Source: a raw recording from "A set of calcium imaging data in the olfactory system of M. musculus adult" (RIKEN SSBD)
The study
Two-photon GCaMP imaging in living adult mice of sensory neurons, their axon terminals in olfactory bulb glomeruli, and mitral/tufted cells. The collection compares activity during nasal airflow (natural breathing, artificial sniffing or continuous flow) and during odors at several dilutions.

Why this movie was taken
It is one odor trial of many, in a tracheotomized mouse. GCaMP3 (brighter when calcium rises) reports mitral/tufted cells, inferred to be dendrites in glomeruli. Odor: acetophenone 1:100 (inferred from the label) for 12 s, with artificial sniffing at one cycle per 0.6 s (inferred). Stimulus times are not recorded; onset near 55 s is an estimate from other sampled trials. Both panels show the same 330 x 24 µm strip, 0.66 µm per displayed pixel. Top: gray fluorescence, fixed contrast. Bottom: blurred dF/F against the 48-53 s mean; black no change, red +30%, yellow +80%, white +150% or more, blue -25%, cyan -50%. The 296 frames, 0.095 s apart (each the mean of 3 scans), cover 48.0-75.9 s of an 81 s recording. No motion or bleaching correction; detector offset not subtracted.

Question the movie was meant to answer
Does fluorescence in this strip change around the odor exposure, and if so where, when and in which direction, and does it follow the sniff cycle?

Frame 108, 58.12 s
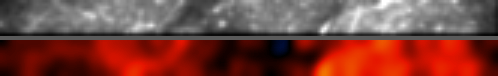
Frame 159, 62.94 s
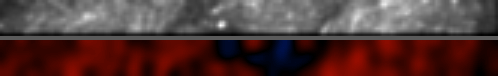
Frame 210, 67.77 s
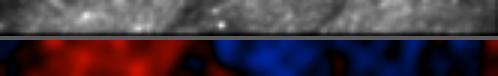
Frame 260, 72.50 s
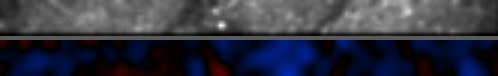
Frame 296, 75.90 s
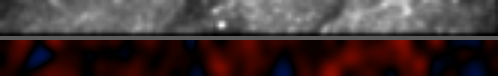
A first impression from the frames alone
Neighbouring glomeruli end the odor response in opposite directions, and the first keeps active patches longer than its mean suggests. Frames: at 67.10-67.86 s the territory beyond the gap is near or below baseline while the first is clearly raised; notes put the flare at 25% at 67.48 s. The notes describe the first as back to about 1% by 68.33 s, but the 68.71 and 69.47 s frames still show positive patches in its interior while the other two territories undershoot. The post-response may therefore last at least two more seconds in a subset of dendrites. Inference: odor lingering at that receptor, release from inhibition, or a true off-response. The notes report the same order of endings in three other trials.

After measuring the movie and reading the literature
One glomerulus stays active after its neighbours switch off
After a 12-second smell appears to end, one patch of olfactory-bulb output dendrites stayed above its resting level for at least three seconds in 4 of 4 recordings of the same strip, while two neighbouring patches fell to about or below rest.

Limits first: the valve time is not recorded, odor duration was never varied, and no receptor-axon imaging, drug block or blank trial exists in these files. So the cause cannot be tested, and odor end is inferred as onset plus 12 s.

What is seen is simple. Two neighbouring territories of M/T dendrites (inferred) respond to the odor, adapt, and at about the expected end drop: T2 to 6-10% below rest, T3 to within about 2% of rest. The first territory does not drop with them. It stays 10-21% above rest for the next three seconds in 4 of 4 movies. The difference T1-T3 is larger in that window than in any other 3-s window of the same trial, including odor onset, in 4 of 4. The main movie is the tightest case, 10.7 against 9.2 points.

The stronger wording, that glomeruli end in opposite directions, survives only partly. T1 rises clearly at the end in 2 of 4 movies. In the main movie its flare to 28% at 67.48 s is real, but a step that large occurs at 7.6% of other times in that trial; in movie 22 T1 falls. T1 also starts rising before T3 falls in 3 of 4 trials, which argues against release by T3. The mean step across four trials beats random placements, but these placements overlap and there are few independent windows.

The patches are reproducible within the window (r 0.94), but similar unevenness occurs in T3, and T1's pattern persists to 72-75 s. Nearly all of T1 is raised in most trials. I therefore do not support a special subset of dendrites.

Could processing have made it? Sniff-cycle averaging removes sampling phase but blurs times by about 0.3 s. Motion at odor end is at most 0.17 px and explains little. Focus change and slow baseline drift cannot be fully excluded in a thin strip with a short baseline, and could contribute to the late tail, but not easily to abrupt falls in two territories beside a raised third.

The most economical reading is prolonged drive of T1: lingering odor or slow decay (45%, inference). An offset response or disinhibition is next (35%). A washout through a preferred concentration would combine them; M/T glomeruli with such curves are known.

Nearest known paper opened is PMC3578271, with OFF responses in 2% of 91 glomerular regions and rebound after inhibition. What remains new is a repeated contrast between adjacent territories in one strip, one odor and probably one animal. The source paper was not readable and may plot it.

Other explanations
1. Offset response, or release from inhibition when neighbours fall: about 35%. For: clear step in 24 and 25, mean step above 3,000 random placements. Those placements overlap heavily and correspond to only about 6-8 independent windows per trial, so the p value is overstated. Against: no step in 22, ordinary size in 21; T1 begins rising before T3 falls in 3 of 4, contrary to release by T3. My first timing argument (peak at onset+12.4 to 13.0 s) used a search window limited to 11.8-14 s, so it is weak. In a search of all later times the largest T1 step is at onset+11.5/9.9/12.1/11.9 s, near the end in 3 of 4. Background subtraction gave a rise in 4 of 4, but the gap signal itself falls then, which partly creates that rise.

2. T1 bursts unrelated to the end, on top of a raised level: about 12%. For: late maxima of 11-25%. Against: the difference repeats in 4 of 4.

3. Focus, motion or baseline drift: about 8%. For: patterns persist to 72-75 s in all territories. Against: shift small, change of T2/T3 step-like.

A non-monotonic concentration response during washout (PMC11908152) lies between explanation and rival 1 and could explain both tail and rise.

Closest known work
Nearest: PMC3578271 (opened). Juxtaglomerular cells and glomerular regions in mouse; 3% of responding cells and 2% of 91 responding glomerular regions were OFF, OFF cells tracked stimulus duration, and 4 of 7 odor-inhibited cells rebounded. Same: post-odor calcium activity at glomerular scale. Different: here an M/T indicator (inferred) and an onset-responding territory staying up beside two that fall, over four repeats.

PMC11908152 (opened): M/T glomeruli with non-monotonic concentration curves; no match for offset, rebound or persistence.
PMC3610170 (opened): apparent offset responses in awake mice with sniff bursts; here the sniff period is constant.
PMC7073388 (opened): homologous glomerulus pairs decay alike; here the territories are neighbours.
PMC4585128 (opened): habituation after 30-s odor; no different endings in passages read.
PMC4219419, PMC8127944, PMC4672005 (opened): nothing matching in passages read.

Left as new: only this particular repeated difference between adjacent M/T territories. The search is incomplete: two last searches were refused, including one for odor afterimage.

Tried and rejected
Rejected as causes of the difference: sniff-phase sampling (one-cycle average), lateral motion or defocus, clipping or repeated frames.

Withdrawn from my first version: an offset rise as the leading explanation; the peak latency as a timing test; background subtraction as evidence for a rise in 4 of 4; patches as a special feature of T1; and the statement that sniff-locked amplitude fell in T2 and T3 but not T1. After odor it fell in T3 and T2 in 4 of 4, and in T1 it also fell in movie 21 (5.2 to 4.5) while rising in 3 of 4.

Processing: rigid registration, 3-scan means and one-cycle averaging blur event times by about 0.3 s each way, so orders within that range are not resolved; they cannot create opposite levels lasting 3 s. The narrow strip hides the rest of each territory and z-motion. The excerpt leaves only about 6 s of stable baseline and cuts the late tail. The unsubtracted detector offset and display black level affect percentages, not sign. Colour blur (4 um) affects patch shape in the lower panel.

